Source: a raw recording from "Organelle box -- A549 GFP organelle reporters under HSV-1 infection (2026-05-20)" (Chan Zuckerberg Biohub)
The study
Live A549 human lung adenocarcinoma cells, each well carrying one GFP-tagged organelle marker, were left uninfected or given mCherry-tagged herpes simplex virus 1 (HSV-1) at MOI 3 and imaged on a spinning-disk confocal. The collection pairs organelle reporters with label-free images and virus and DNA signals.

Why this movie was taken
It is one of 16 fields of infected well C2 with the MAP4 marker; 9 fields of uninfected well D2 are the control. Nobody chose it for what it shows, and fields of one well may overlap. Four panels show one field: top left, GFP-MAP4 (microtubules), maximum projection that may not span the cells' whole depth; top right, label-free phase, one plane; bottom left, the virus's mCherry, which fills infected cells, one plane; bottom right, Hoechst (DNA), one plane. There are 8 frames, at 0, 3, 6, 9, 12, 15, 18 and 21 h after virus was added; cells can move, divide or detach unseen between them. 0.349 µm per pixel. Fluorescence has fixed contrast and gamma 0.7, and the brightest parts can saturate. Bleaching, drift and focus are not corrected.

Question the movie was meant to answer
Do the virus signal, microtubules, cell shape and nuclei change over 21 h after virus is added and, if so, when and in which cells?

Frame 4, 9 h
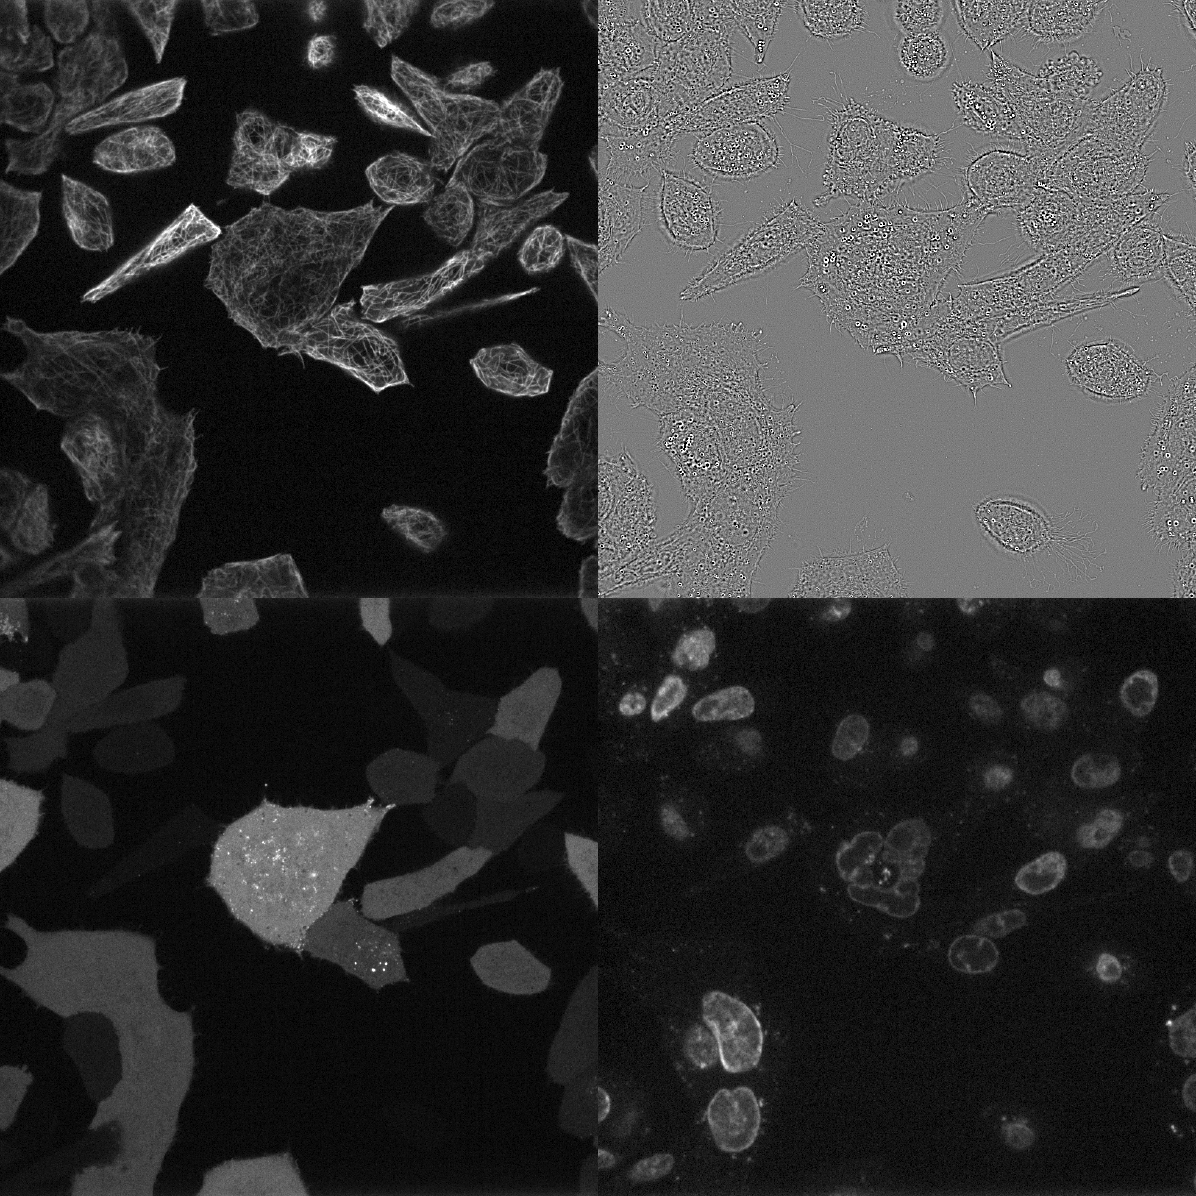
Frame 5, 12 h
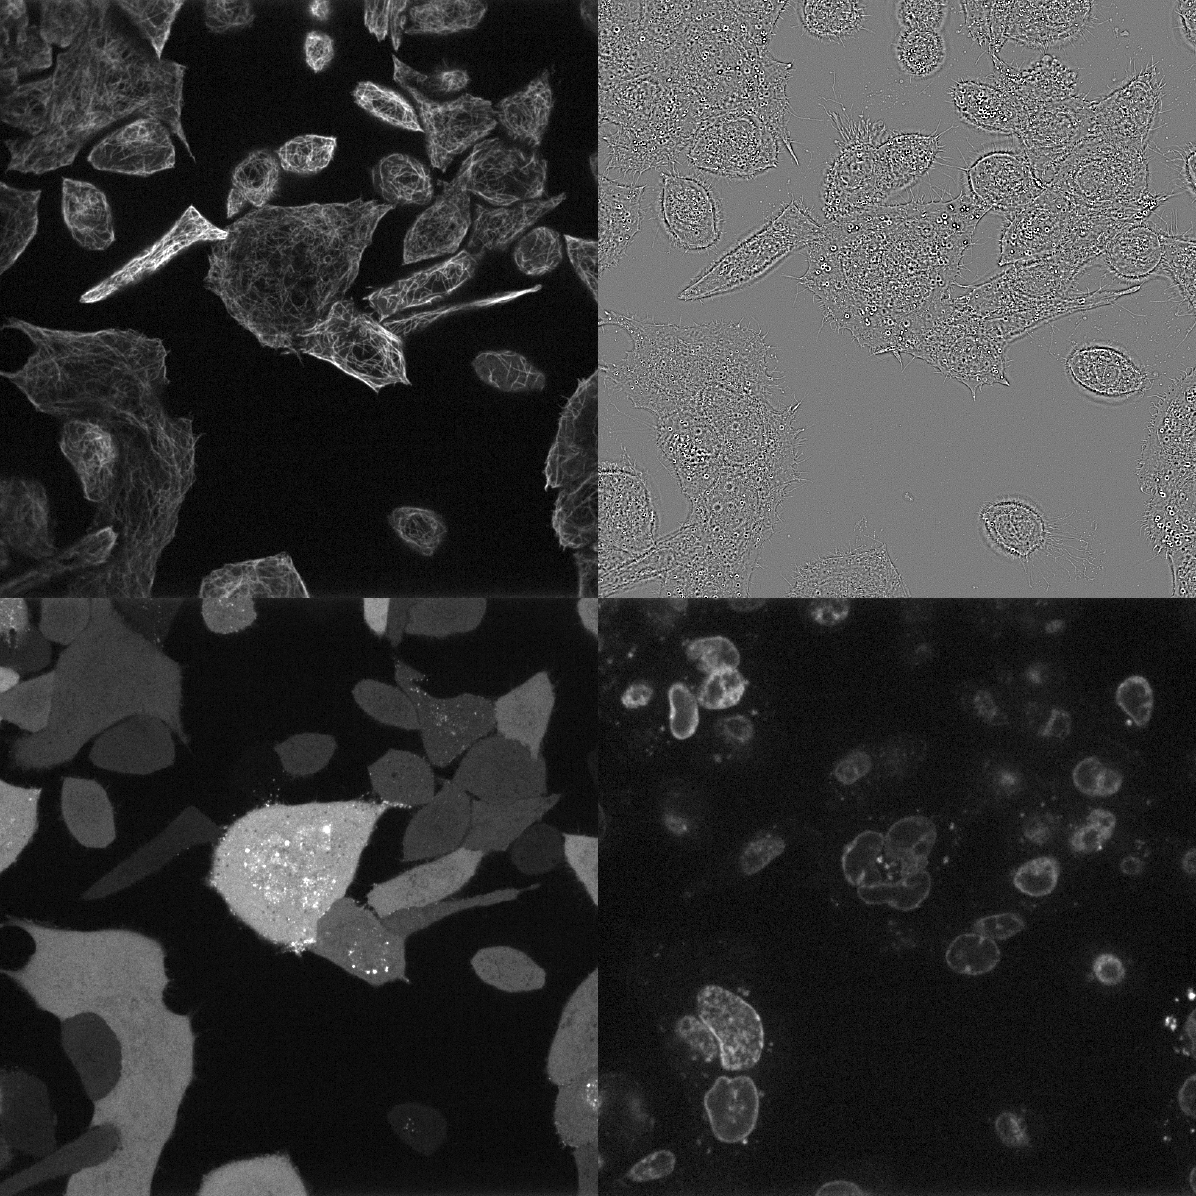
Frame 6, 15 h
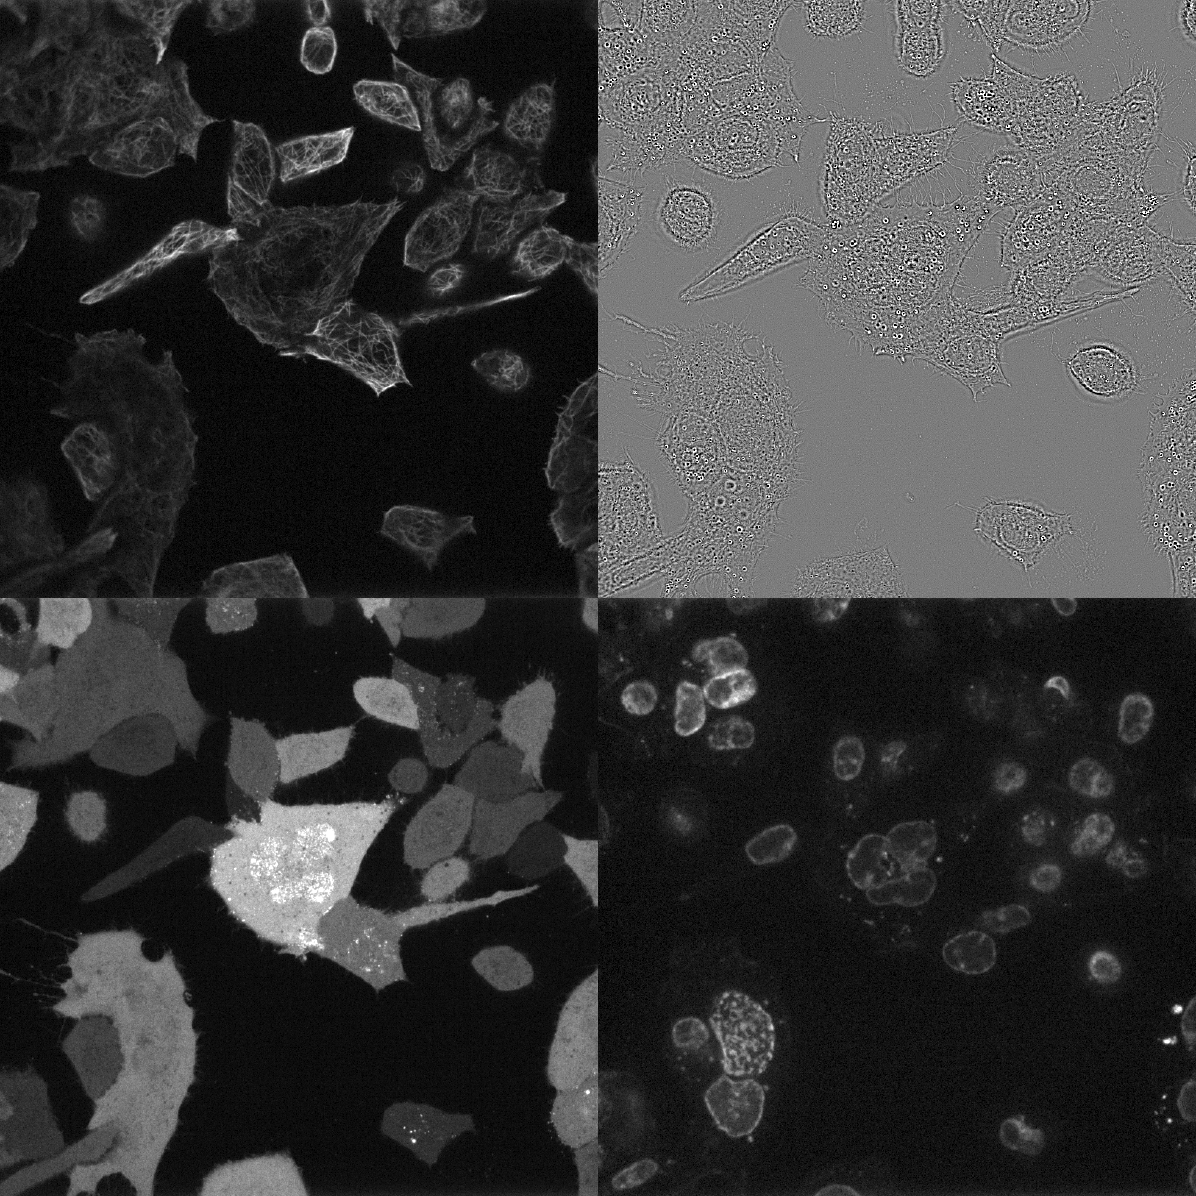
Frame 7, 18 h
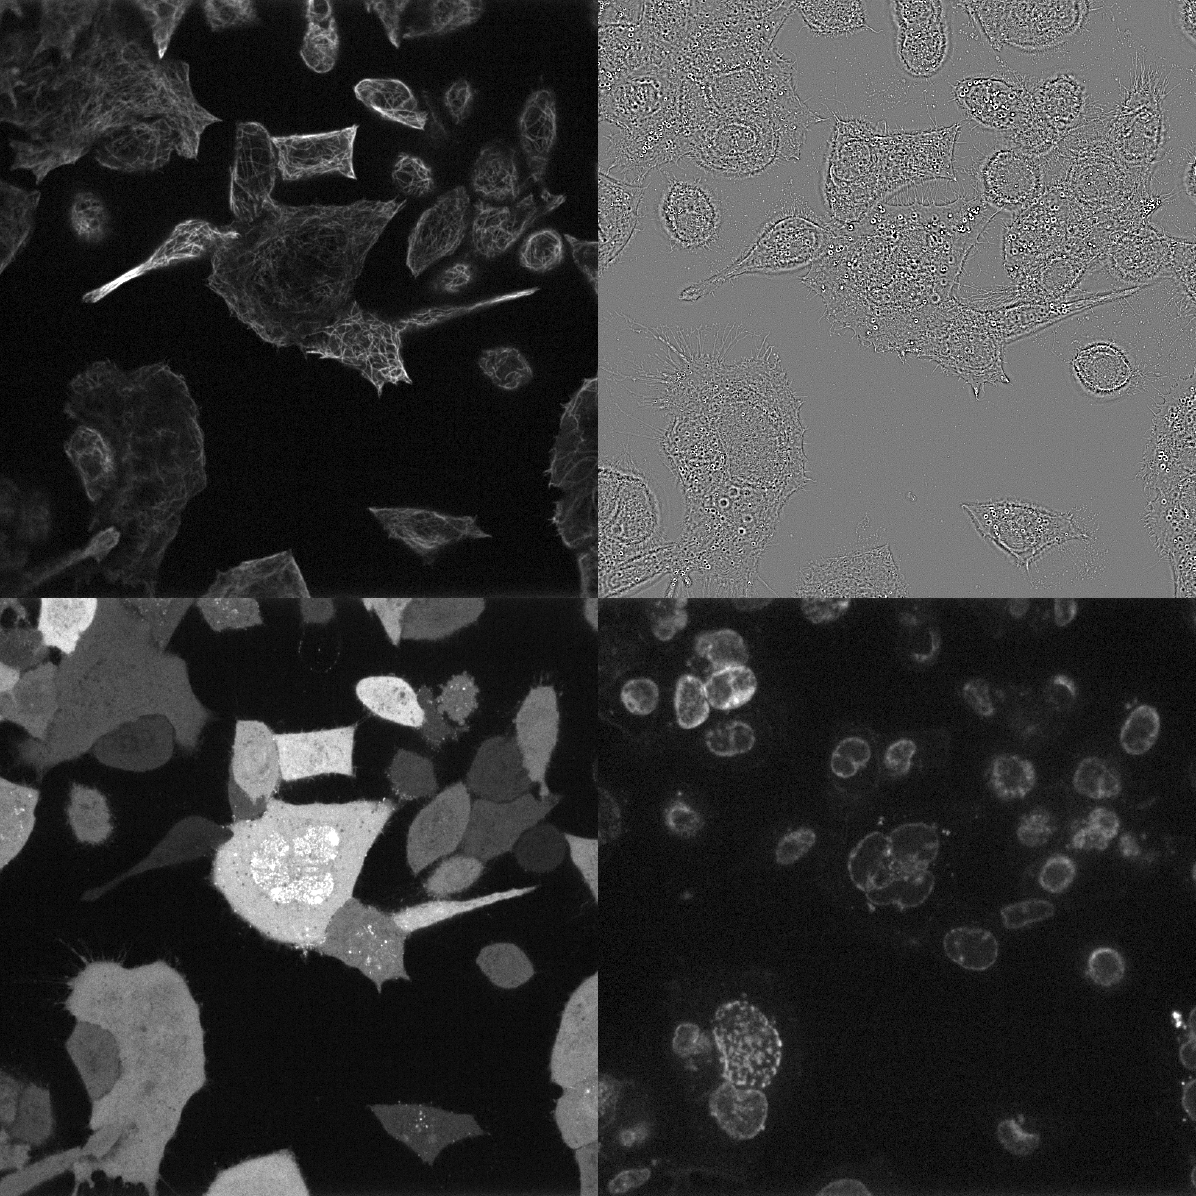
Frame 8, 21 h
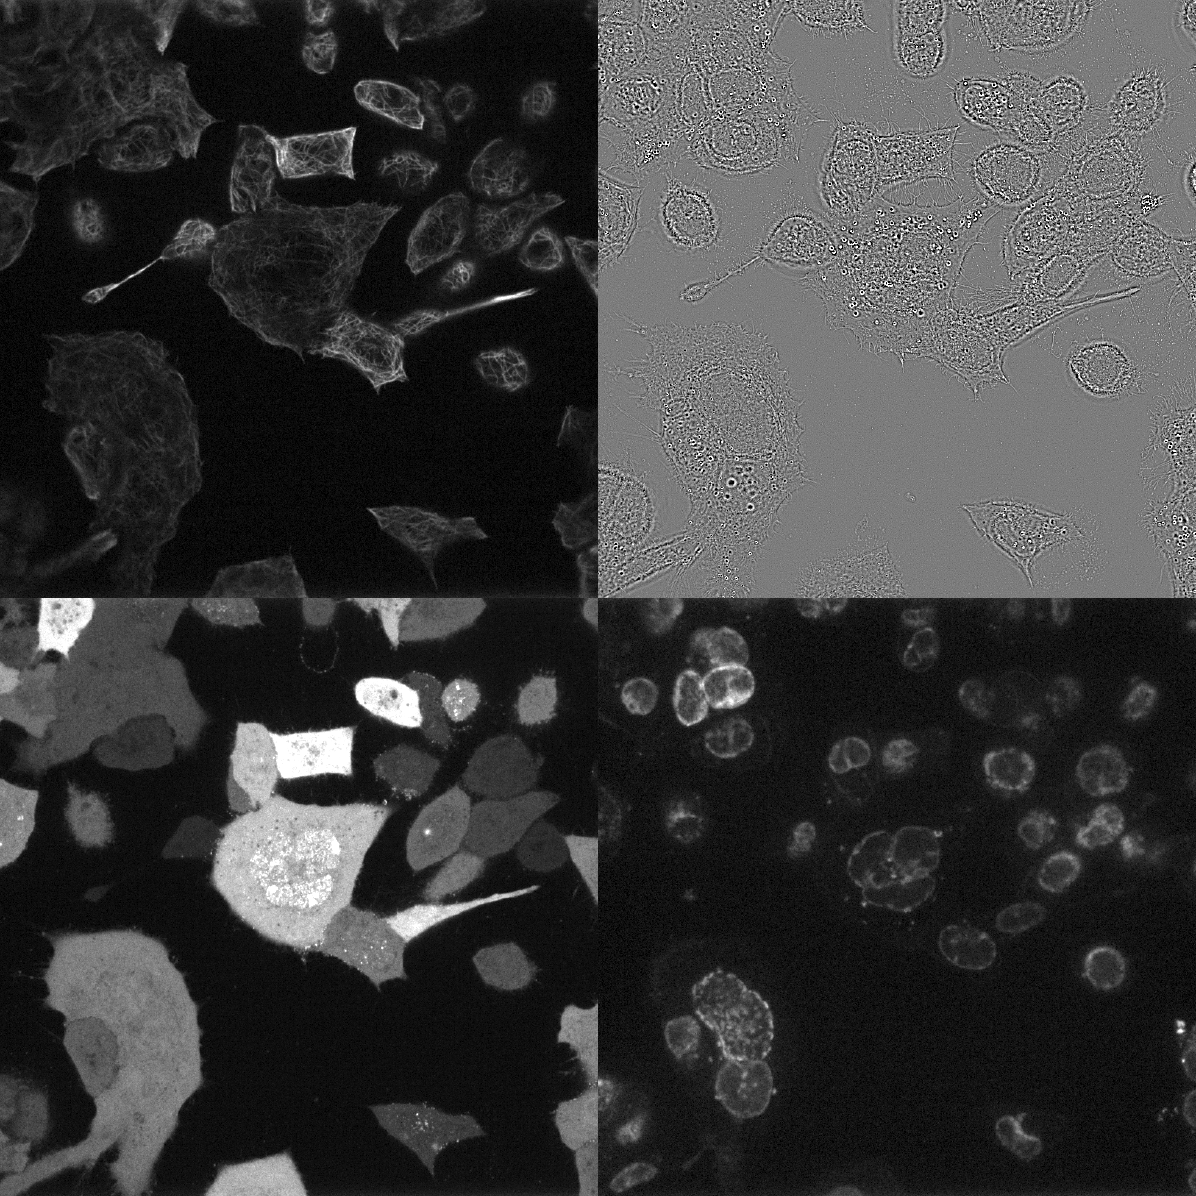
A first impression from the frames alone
A reporter-dark cell is ringed by mCherry dots and has nuclei remodelled like infected ones. Seen: mCherry dots trace a closed outline around an interior at background at 18 and 21 h. The earlier notes record a Hoechst crescent and then rimmed hollow nuclear compartments there, and a MAP4-positive cell occupies the site. Known: rimmed nuclei are expected when replication compartments displace chromatin. Inference: either infection without detectable reporter with neighbour-derived virions bound to its surface, or a dying cell whose cytoplasmic mCherry leaked out. Either would mean that mCherry undercounts infection.

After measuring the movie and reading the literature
Dark cell ringed by virus-reporter dots
In a herpesvirus-infected dish, one rounded cell that was never seen to glow red with the virus reporter becomes outlined by red dots as the cell touching it turns red, and its nucleus looks hollow and rimmed like those of its infected neighbours.

What cannot be tested comes first: there is no viral stain, viability dye or particle tag, so infection and the dots' origin are inferred.

The ring itself is real. At 21 h a beaded mCherry line follows the outline of a rounded MAP4-positive cell, about 0.7 um outside its microtubule edge, while the interior equals background in all eight frames. At 21 h no other dark position scores as high (0.063 against 0.023). The 18 h ring is weaker: it beats its own frame (0.026 against 0.014) but not the best chance position at 15 h (0.045). A bright neighbour hides the upper end, so 'closed' is too strong.

The dots gather as that touching neighbour's grey level rises fivefold between 9 and 21 h. This favours material from outside: shed particles, or a thin sheet of the neighbour, which 0.35 um pixels cannot separate. Leakage is unlikely because the cell was never seen positive, though 3 h gaps leave room. The mCherry and Hoechst panels are single slices, so projection cannot create the ring, but a different mCherry plane could darken the interior. MAP4 is a projection, which limits the exactness of the 0.7 um offset. Display gamma lifts dim dots but does not place them on an outline, and the ring is not saturated.

The nucleus shows a crescent at 18 h and two rimmed hollow compartments at 21 h. A hollow nucleus normally accompanies mCherry: at 9 h, 32 of 72 positive nuclei and 0 of 23 dark ones were hollow; at 21 h, 44 of 95 positive and 8 of 127 control nuclei were, and none of those 8 looked compartmented. Rimmed chromatin around replication compartments is established, so infection is likely. A death-related or single-plane pattern remains possible.

Repeats are thin. Of four mCherry-dark cells at 21 h in four fields, one is ringed. Three are not, two of them close to bright cells. A C2_5 dark cell has a multi-hollow nucleus at 15-18 h, but its index rises to 0.47 at 21 h. A C2_10 dark cell keeps a bright, uncompartmented nucleus. So the complete pattern is one cell in one well. The reader's claim that mCherry undercounts infection is possible but small, and reporter onset after 21 h would explain it too.

No paper accompanies the record. The nearest opened result, PMC10883806, shows HSV-1 particles passing to an uninfected neighbour that later becomes infected. Particles staying on cell surfaces and reporter-negative exposed cells are also in print. Only the combination in one cell was not found. Viral antigen and surface glycoprotein staining with a membrane dye would decide it.

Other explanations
1. Thin mCherry-filled sheet or processes of the upper neighbour wrapping or overlapping the cell. For: nearly continuous line, joins the neighbour's lower corners at 18 h, phase shows both cells in one outline. Against: beaded, no fall in brightness away from the neighbour. About 30%; not separable at 0.35 um per pixel.
2. Dying cell that leaked its own mCherry. Against: never positive at a sampled time; MAP4 filaments and phase texture persist. A rise and loss within 3 h is possible, and no viability dye was used. About 5%.
3. mCherry plane misses the cell body. Against: dots trace the full cell width and the nucleus is in the Hoechst plane; the two slices may still differ. About 5%.
4. GFP bleed-through or lensing. Against: MAP4 rim brightest at 15 h with only two dots; no ring on 3 other dark cells. About 2%.
5. Hollow nucleus from apoptosis, lobing or a single-plane cut. For: focus shifts, no stain, nearly no Hoechst signal at 15 h. About 30%.
6. Merely late reporter: positive after 21 h. Consistent with infection, untestable because filming stopped. Against it as routine: 0 of 23 dark nuclei at 9 h were hollow ahead of their reporter.

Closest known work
Nearest, opened (passages): PMC10883806. Live imaging shows a cluster of HSV-1 particles passing from an infected to an uninfected Vero cell, which becomes infected about 4 h later. Same: fluorescent particles from an infected cell reach a neighbour without its own reporter. Differs: bolus through a projection, particle-tagged virus, recipient becomes reporter-positive; no ring on a dark cell with a remodelled nucleus in the passages read.
Opened (passages): PMC11406995, particles stay attached and largely immobile on the cell surface after exocytosis (on the producing cell, tagged virions or gM). PMC7948757, gC-mCherry concentrates at the plasma membrane of rounded late-stage cells (tagged glycoprotein; here mCherry fills most cells). PMC6832731, Hoechst chromatin moves to the nuclear edge as ICP4 compartments grow (reporter-positive cells). PMC6570482, 45% of cells exposed to HSV-1 were ICP4-negative, read by its authors as abortive. PMC10901367, reporter-negative neurons may be infected but silent.
Abstracts only: PMC6695441 (non-professional phagocytosis), PMC5505699 (entosis).
Left as new: only the combination, in one cell, of a background interior, a dot-lined outline and a compartmented nucleus.

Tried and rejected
Automatic rim/core ratio of the target nucleus (2.68) rejected: segmentation caught part of it. A hollow index replaced it; it too uses partly caught objects, so every D2 object below 0.35 at 21 h was viewed, and these are bright nuclei with cytoplasmic dots or nucleoli. Ring versus neighbour brightness over time cannot settle origin: both only rise. Bare-area spots are few (2-24 per C2 frame, up to 3 in D2). The C2_10 dark cell's rise at 21 h came from a box touching its positive neighbour. The C2_15 cell with mCherry puncta is not counted as dark: its 10th percentile is 21 against 15 outside, and the 21 h census does not list it. The census needs MAP4 above a threshold and area over 300 px, so faint dark cells may be missed.

